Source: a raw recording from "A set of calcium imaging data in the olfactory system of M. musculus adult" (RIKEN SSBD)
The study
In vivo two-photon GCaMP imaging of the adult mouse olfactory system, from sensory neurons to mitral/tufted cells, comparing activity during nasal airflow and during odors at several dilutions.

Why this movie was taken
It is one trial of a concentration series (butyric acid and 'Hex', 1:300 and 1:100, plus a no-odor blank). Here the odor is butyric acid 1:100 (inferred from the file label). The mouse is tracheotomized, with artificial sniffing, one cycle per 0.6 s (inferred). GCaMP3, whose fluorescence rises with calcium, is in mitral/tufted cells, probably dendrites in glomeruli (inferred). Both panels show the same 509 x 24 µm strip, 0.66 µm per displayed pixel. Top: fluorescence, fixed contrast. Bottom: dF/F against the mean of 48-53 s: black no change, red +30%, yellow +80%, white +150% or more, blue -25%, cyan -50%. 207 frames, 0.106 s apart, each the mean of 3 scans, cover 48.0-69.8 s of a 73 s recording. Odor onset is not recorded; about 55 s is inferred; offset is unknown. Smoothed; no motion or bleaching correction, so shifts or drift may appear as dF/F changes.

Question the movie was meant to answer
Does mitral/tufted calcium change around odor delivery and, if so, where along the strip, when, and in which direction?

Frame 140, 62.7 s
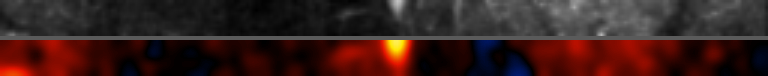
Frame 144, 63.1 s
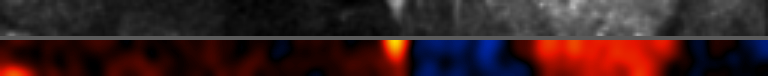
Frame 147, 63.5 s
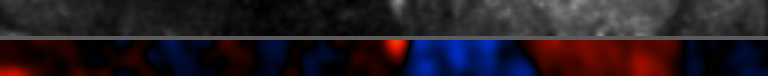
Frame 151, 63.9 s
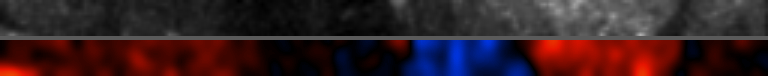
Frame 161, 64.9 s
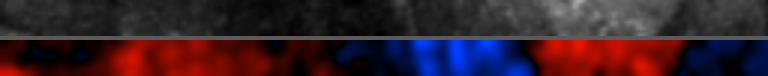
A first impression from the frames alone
Dendrites most excited by butyric acid sink below baseline and lose their airflow rhythm for at least 7 s. Seen: after about 60-125% excitation, calcium passes baseline from 62.6 s, reaches about -15% (about -23% on the brightest processes) by 64.9 s and stays low to 69.8 s. The far border of the deficit coincides with the border of the earlier excitation, and the narrow bands lie on the most excited processes. The earlier notes measured sniff pulses falling from about 4% to 0.5% and found the deficit at 1:300 but not in the blank or Hex trials. The onset is slower and the duration much longer than GCaMP3 decay allows. Inference: lasting inhibition, depressed sensory input, or an intrinsic activity-dependent hyperpolarization. Loss of the rhythm as well as the level suggests that this glomerulus is disconnected from airflow drive after strong odor. Sideways slide is unlikely, because it reversed while the deficit stayed; depth drift is not excluded.

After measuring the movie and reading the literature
After butyric acid, one glomerulus ignores airflow
In one mouse, one of four bulb regions strongly excited by butyric acid then stayed about a quarter dimmer than before and almost stopped pulsing with each artificial sniff for at least 7 seconds, in both butyric acid trials; why is not known.

Mitral and tufted dendrites here pulse with each artificial sniff even without odor. One territory, strongly excited by butyric acid, afterwards became dimmer than at rest and almost stopped pulsing until the clip ended, at least 7 s later.

What could not be tested comes first: no sensory-terminal imaging, drug or structural label exists, so the cause is unknown. The full effect is in one territory of one mouse, in 2 of 2 butyric trials and 0 of 3 trials in which it was not excited. It is 1 of 4 strongly excited regions; a second loses about half its rhythm, and two dim ones show no clear loss.

Fluorescence crossed baseline at 62.7 s and settled near -25% on the offset-subtracted scale, about -14% in the supplied panel. Sniff-locked pulsing fell from 7.4% to 1.0%, against 10.6% in the adjoining patch at the same time; at 1:300 it fell from 9.0% to 0.5%. It was neither a frequency shift nor a by-product of dimming.

Averaging three scans per frame and smoothing act equally before and after odor. The strip slid about 1.3 um and returned while the deficit stayed; that predicts a 1.3% change. At 1:300 no slide was measurable. Depth drift is unlikely but not closed.

Two parts of the first reading change. The decline's time constant of 0.5-0.65 s does not show a slow onset. And depth follows earlier airflow pulsing at least as well as odor excitation (rho -0.73 and -0.97 against -0.61 and -0.70), even when pulsing is measured in other trials. That suggests the missing signal is the airflow-driven one.

Several results go against sensory-input loss as the whole story. The second excited glomerulus loses half its rhythm while its calcium ends high. During Hex, the right territory dims 18% and loses most of its rhythm without clear excitation, and the fibre territory itself pulses less; inhibition could therefore do this. The link between late level and earlier pulsing is also present, more weakly, in Hex 1:100.

Suppression of odor-excited glomeruli for seconds after odor is published in mice (PMC13066794), and suppressed mitral/tufted responses usually accompany reduced glutamate input (PMC8059884). What I did not find is near-complete loss of sniff locking after odor. The likely source paper was not readable and may plot these traces. This is a new case of a known kind; imaging sensory terminals in this glomerulus for 30-60 s after odor would separate input loss from inhibition.

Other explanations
1. Inhibition in the bulb or onto sensory axons, about 35%. For: during Hex, without its own clear excitation, the right territory falls 18% with rhythm 9.1-9.4 to 1.4-2.4 (2 of 2 Hex trials), and the fibre territory itself falls 5-9% with rhythm 9.6 to 5.4 in Hex 1:300 and 9.5 to 7.8 in Hex 1:100. PMC13066794 favours circuit mechanisms. Against: must be steady for 7 s within one territory; untested.
2. Intrinsic after-hyperpolarization or threshold adaptation of these cells, about 12%. For: confined to excited dendrites; depth correlates with excitation. Against: 3 other strongly excited regions do not show the full effect.
3. Focus drift, slide, bleaching, damage, about 4%. Against: 1:300 has no measured sideways shift and pattern correlation 0.91-0.95; slide predicts -1.3%; neighbours keep pulsing; rhythm falls more than brightness. For: pattern correlation in the fibre territory of 1:100 drops to 0.71 at 65-67.5 s; depth has no direct control.
4. Residual odor in the nose, about 4%. No air or stimulus trace to exclude it.
5. GCaMP3 nonlinearity could exaggerate the rhythm loss at low calcium; it cannot create the fall in level.

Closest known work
Nearest opened: PMC13066794: two-photon GCaMP6f of mitral/tufted dendrites in mouse glomeruli; glomeruli active during odor are suppressed after it, odor information persists 10-15 s or more. Same: post-odor suppression of excited glomeruli for seconds. Differs: a search for respiration, breath and inhalation gave no sniff-locked analysis. Left as new: near-complete loss of sniff locking in one territory, and rhythm and level going separate ways in another.
PMC8059884 (opened, 19, 33): mitral/tufted suppression nearly always accompanied by reduced glutamate input; offers OSN adaptation, receptor inhibition or external tufted cells. Same: an input-side cause is plausible. Differs: window ends 0.5 s after odor.
PMC7378796 (opened, 34): sniff-locking of OSN input and mitral/tufted cells, with mechanosensation cited; passages read do not report loss after odor.
PMC5719977 (opened, 29): mitral cells adapt to continuous odor in Thy1-GCaMP3 mice; no post-odor rhythm in passages read.
PMC4672005 (opened, 20) adaptation and intensity; PMC6597857 (opened, 30) inhalation-linked dynamics; neither, in passages read, shows post-odor rhythm loss.
PMC3761593 (Patterson 2013, odor afterimage) and PMC6666444 (Lecoq 2009, peripheral adaptation): attempted, not in the open collection (22, 35), known by title only.

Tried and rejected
Rejected: sideways slide (predicts -1.3%); global drift, bleaching or loss of artificial sniffing (neighbours pulse); frequency shift or doubling of the rhythm; shared-denominator origin of the spatial map (raw units and other-trial rhythm maps); special slow onset (tau 0.5-0.65 s); 'strong excitation always leaves a deficit' (1 of 4 excited regions shows it in full).
Weak evidence, not used: dim regions. x 330-375 (excited 336-415%) ends at -11% (1:100) and -19% (1:300) and rhythm goes 6.1 to 4.6 and 1.4 to 2.7; x 240-310 (excited 207-269%) ends at +24% and +8%, rhythm 2.6 to 7.8 and 4.5 to 3.8. Their floors reach several percent. x 330-375 also dips 20-24% after Hex 1:100 (baseline SD 19%), so 'no deficit in Hex' holds for the fibre territory, not the whole strip.
Processing: displayed frames average 3 scans (0.106 s against a 0.6 s cycle) and are lightly smoothed, equally before and after odor, so cannot remove the rhythm in one place. The 48-69.8 s excerpt hides recovery. Baseline choice and offset subtraction change the percentages, not the sign.
Checks failed for software and index reasons.

